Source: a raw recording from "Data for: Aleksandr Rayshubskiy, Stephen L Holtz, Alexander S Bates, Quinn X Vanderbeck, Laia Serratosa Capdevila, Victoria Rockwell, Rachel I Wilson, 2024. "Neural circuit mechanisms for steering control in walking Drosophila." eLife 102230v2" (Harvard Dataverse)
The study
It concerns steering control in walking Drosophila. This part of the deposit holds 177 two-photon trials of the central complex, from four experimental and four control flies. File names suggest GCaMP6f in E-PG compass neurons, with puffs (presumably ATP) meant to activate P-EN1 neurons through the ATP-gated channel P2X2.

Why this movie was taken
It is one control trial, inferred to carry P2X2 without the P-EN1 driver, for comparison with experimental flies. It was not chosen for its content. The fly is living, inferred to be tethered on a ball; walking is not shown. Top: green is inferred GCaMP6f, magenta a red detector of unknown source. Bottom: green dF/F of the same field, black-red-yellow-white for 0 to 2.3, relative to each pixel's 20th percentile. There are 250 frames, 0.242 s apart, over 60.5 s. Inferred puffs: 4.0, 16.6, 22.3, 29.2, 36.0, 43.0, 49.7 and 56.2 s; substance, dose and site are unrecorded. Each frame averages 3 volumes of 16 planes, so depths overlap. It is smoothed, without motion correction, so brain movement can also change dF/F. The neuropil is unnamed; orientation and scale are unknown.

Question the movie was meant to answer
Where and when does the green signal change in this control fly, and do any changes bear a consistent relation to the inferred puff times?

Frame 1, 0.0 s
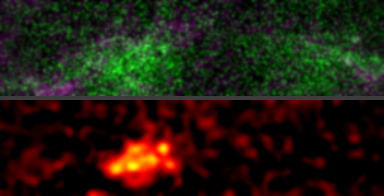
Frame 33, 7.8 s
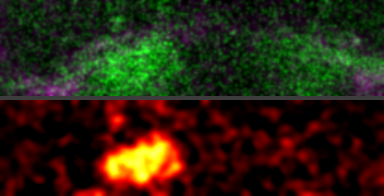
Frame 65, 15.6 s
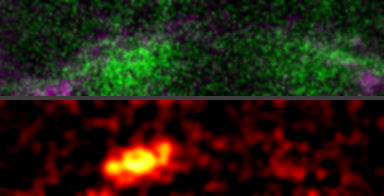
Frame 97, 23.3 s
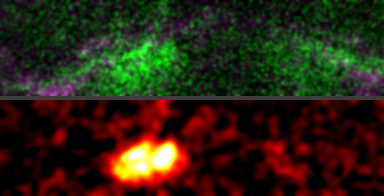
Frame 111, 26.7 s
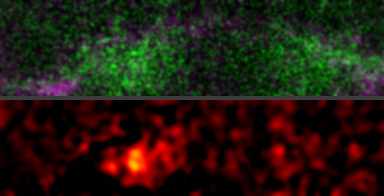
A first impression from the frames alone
The border arc stays silent while the bump fills the region it outlines, and switches on only as the bump leaves. From 0 to about 31 s the first region is at or beyond the display limit, yet dF/F along its border arc stays near the flicker level, although the arc is faintly visible in raw GCaMP (e.g. 17.3, 27.2 s). At 32.8-33.3 s the interior collapses and the arc lights to nearly 2. It is later active whenever activity sits at the field edge nearby (41.1, 51.8, 55.4 s). The arc therefore does not simply follow 'the bump on its own side', as the notes suggest. Its neurites probably belong to E-PG columns other than those in the adjacent neuropil, for example fibres passing around the structure to a neighbouring wedge, or to another cell type. The second region's arc behaves differently, rising together with its own region's core at 34.0-34.7 s.

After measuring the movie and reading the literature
Compass rim fibre ignores the bright wedge beside it
In one fly's compass, a fibre along the ring's edge stayed quiet for 31 seconds while the tissue beside it was very active, then lit when activity moved to a lower part of the ring; 4 of 7 such fibres in four flies followed the lower ring on their own side.

What limits this first. The arc's lower-ring tuning holds in 6 of 10 arc-by-movie tests, that is 4 of 7 distinct arcs in 3 of 4 flies. It fails on contrast for the right arc of fly04, the left arc of fly19 and the left arc of fly22, and in fly22 the arc follows the adjacent upper region. No single planes or tracing were available, so the identity and course of the fibre are untested.

E-PG compass neurons each serve one wedge of the ellipsoid body and together hold one moving bump. In this control trial the bump stays 31 s in the upper-left ring, crosses the lower edge of the field, visits the right and ends near the bottom.

The main observation is real. A fibre outlining the first region stays at 0.257 while the region is at 0.536, then rises to 0.585 as the region falls to 0.278. Its early contrast never leaves noise and has zero correlation with the interior. Red anatomy and registration do not change at the transition. It is not tied to a puff. A second, lower strand follows the adjacent bump, so neighbouring bundles carry different signals.

That evidence is one transition. After 36 s the arc follows the middle edge and the interior about equally (betas 0.27 and 0.30), and red along the arc also covaries weakly with the edge (p 0.025), so late flicker is poor evidence. The right arc of this fly cannot be separated from its surroundings.

The stronger support is fly02, framed lower on the ring. Both arcs in both trials follow the lower ring on their own side, with contrast betas 0.53-0.64 and raw betas 0.65-0.81, none of the circular shifts as large, peaked on the line, and null in red in the trial where red was run. Fly19's right arc agrees (0.74), though some of that signal spreads 9 px beyond the line, and its lower-right bump follows P-EN1 puffs. In fly04_09 the bump never leaves the adjacent region and the arc stays quiet.

Projection and averaging: 16 planes and three volumes are averaged, so an arc and the tissue under it may lie at different depths. This can create the appearance of an outline round a region. It does not easily create opposite time courses, but could hide weak early arc activity or mix signals.

The best reading is that this arc is a passing bundle for a lower wedge (about 75%). EPGt, which innervate bottom wedges, would look the same. Known one-wedge anatomy predicts the result; what remains new is a functional example in a few rim fibres. The source-paper passages read do not mention it.

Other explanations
Depth or lateral shift at about 32 s (about 6%): red image and registration are unchanged across the transition, but late red along the arc does covary with the middle edge (p 0.025), and a shift invisible in red is not excluded without single planes.
Arc active early but hidden by depth averaging or the bright bump (about 5%): the ridge is visible early but its contrast does not exceed noise.
Blur or scatter from the lower ring onto the line (about 4% as whole cause): betas peak on the line in fly02, less sharply in fly19 right.
Other labelled cells, notably EPGt, which innervate bottom wedges (about 10%): same tuning, not distinguishable here.
Display effect of the 20th-percentile F0: darkens the early dF/F but the raw arc doubles, so not the cause.
Puff response: bump leaves about 3 s after the 29.2 s puff; puff-locked changes are mixed in sign.

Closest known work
Nearest opened: PMC5440168 (Turner-Evans 2017; keyword passages). Same: each E-PG neuron arborises in one wedge, one bridge glomerulus and the gall, and wedge activity forms one moving bump, so a neurite should carry its own wedge's signal. Left as new: a recording showing that particular rim fibres are tuned to a wedge other than the one they outline.
PMC6278638 (Omoto 2018; keyword passages): 60D05 E-PG anatomy in ellipsoid body, bridge and gall; no activity and no wedge-by-wedge route in the passages read.
PMC9477501 (Hulse 2021; keyword passages): connectome, EPGt in the bottom wedges; would contain the fibre routes, but no statement of them was found.
PMC6283239 (Wolff and Rubin 2018; keyword passages): cell catalogue; no such route found.
PMC4407839 (tried as Wolff 2015): could not be opened.

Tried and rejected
First registration failed on a library argument (redone). A syntax error (redone). Unaligned arc ROI on fly04_09 gave negative contrast; redone after alignment (2.3, 3.4 px), arc contrast mean 0.070, max 0.129, no region significant. fly04_14 right arc: contrast null. fly19 left arc: contrast null twice. fly22 left arc: null for lower-left, positive for upper-left. fly02_13 and fly19 were first tested unregistered; registration changed little. ROIs and arc lines were drawn by eye from mean images after seeing the factorisations, for fly02_14 also after a seed-correlation map, so they are not blind; fly02_13 used the lines drawn for fly02_14. Shift p-values are per region and not corrected for multiple tests. Puff-locking: none consistent. fly02_14 red control was not run.

